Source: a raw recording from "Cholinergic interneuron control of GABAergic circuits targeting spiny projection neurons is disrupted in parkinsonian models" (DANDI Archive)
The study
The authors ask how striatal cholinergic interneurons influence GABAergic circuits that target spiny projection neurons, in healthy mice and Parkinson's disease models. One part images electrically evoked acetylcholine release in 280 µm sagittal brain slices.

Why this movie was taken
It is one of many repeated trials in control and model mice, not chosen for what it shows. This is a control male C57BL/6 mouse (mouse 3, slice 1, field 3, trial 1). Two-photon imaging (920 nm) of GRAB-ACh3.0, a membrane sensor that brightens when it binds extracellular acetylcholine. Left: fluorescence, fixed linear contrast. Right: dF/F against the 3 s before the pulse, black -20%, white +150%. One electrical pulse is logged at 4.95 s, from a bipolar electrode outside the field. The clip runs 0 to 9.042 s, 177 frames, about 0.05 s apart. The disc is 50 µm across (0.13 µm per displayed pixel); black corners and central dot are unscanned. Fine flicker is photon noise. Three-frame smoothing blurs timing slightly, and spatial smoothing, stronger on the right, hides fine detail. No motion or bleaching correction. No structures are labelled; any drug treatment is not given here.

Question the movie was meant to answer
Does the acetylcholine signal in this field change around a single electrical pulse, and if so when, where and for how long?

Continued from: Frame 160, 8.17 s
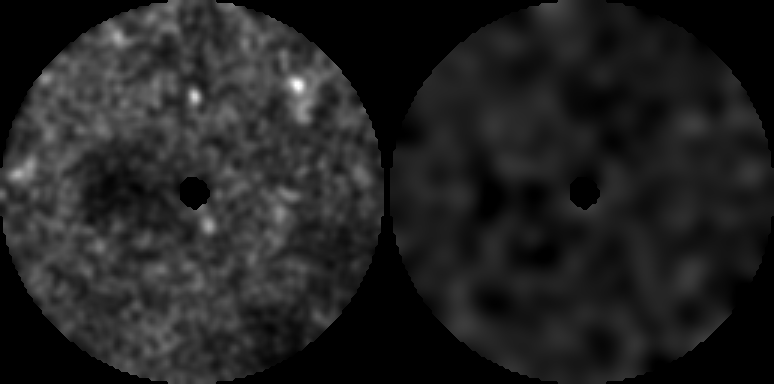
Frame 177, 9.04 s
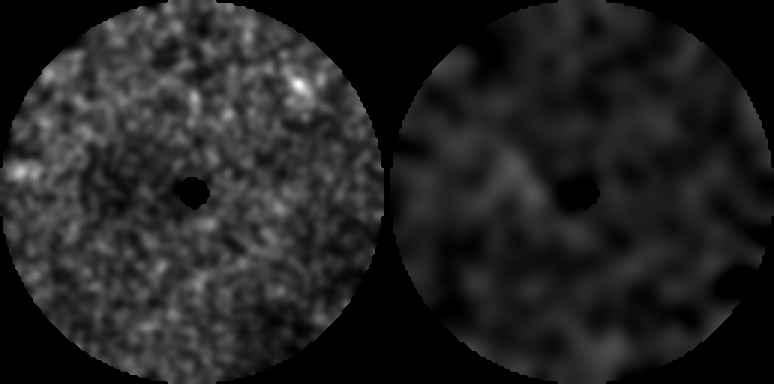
The striatal neuropil ends the recording at its resting acetylcholine balance, about four seconds after the pulse, with no resolvable second release by the cholinergic axons. GRAB-ACh3.0 stays about 2% below baseline, with no field-wide rise or further clear decline; this small offset is best read as the tail of the slow bleaching or drift seen from the start.

A dF/F patch over the putative cell body and its side toward the unscanned centre appears at 9.04 s but not at 8.89 s. It lies over sparse sensor, and the final frame is noisier, probably because smoothing has no later frame to use; release there cannot be tested without a following decay. The thin process from the edge shows again around 8.48 s, supporting a fixed structure near the detection limit.

In this trial, one pulse evoked one field-wide acetylcholine response, roughly doubling sensor signal within about 0.1 s and fading within a second. Rapid breakdown and sensor unbinding probably shaped that decay; autoreceptor braking and scattered firing remain untested.

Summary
Striatal cholinergic interneurons fill the neuropil with overlapping axons, and GRAB-ACh3.0 on local membranes reports the acetylcholine they release. From 0 to 4.83 s no transient rose above the noise; a field-wide event of about 3% would have stood out, although steady or scattered release could be hidden in the relative baseline. Around the 4.95 s pulse the sensor brightened across the field, probably because many axons released almost together. Central neuropil peaked just over 100% above baseline at 4.98 s and outer neuropil near 90% at 5.03 s. The rim's lag is best explained by scanning: the rim appears to be sampled before the centre in each frame, and other recordings, from control and model mice, show the same order. From 5.09 s the signal fell everywhere, halving by about 5.2 s and reaching about 2% by 5.91 s, with a time constant near 0.23 s. Acetylcholinesterase, diffusion and sensor unbinding probably shaped this decay. No second field-wide event followed by 9.04 s. Beneath all this the field dimmed slowly, from about 3% above baseline at the start to 2% below it at the end, probably from slight bleaching or drift.

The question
Yes: acetylcholine signal changes around the pulse, and this movie shows it clearly at field scale. The rise is visible at 4.88-4.98 s, peaks at 4.98-5.03 s, halves about 0.2 s later and nears baseline at 5.60-5.91 s. It involves nearly all the neuropil, with weak responses in sensor-poor patches and almost none in the brightest fixed spot. Allowing for the smoothing, the rise begins in the frame that contains the pulse, so the small apparent lead needs no release before it. The answer is partial on finer points: latency shorter than a frame is unresolved, release sites cannot be mapped, and the sensor probably outlasts release. One trial cannot establish reliability, receptor dependence or disease effects.

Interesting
1. The decay looks close to a single exponential near 0.23 s. In other striatal slices, cholinesterase inhibitors prolong evoked GRAB-ACh3.0 signals (PMC13449880, PMC10579353), so breakdown probably helps set it, but this movie cannot separate breakdown, diffusion and sensor unbinding. Confidence is high for the decay, low for its cause. Partial cholinesterase block, or displacing acetylcholine with a muscarinic antagonist, at recorded temperature would test it.

2. A patch beside the centre, roughly 10-12 µm across, gains only about a quarter as much signal as the neuropil around it. It could be a cell body excluding the sensor; confidence is moderate. The brightest fixed spot hardly changes, so brightness alone does not mark responsive membrane. A cell fill or spiny-neuron marker would identify the patch.

3. No field-wide rebound or clear undershoot follows the response; the late 2% deficit continues a decline begun before the pulse. The interneurons may have resumed scattered firing, or tonic acetylcholine may be too low for a pause to show. Confidence is high that no large rebound occurred, low about the reason. Simultaneous interneuron recordings, averaged trials and muscarinic block to reveal tonic occupancy would help.

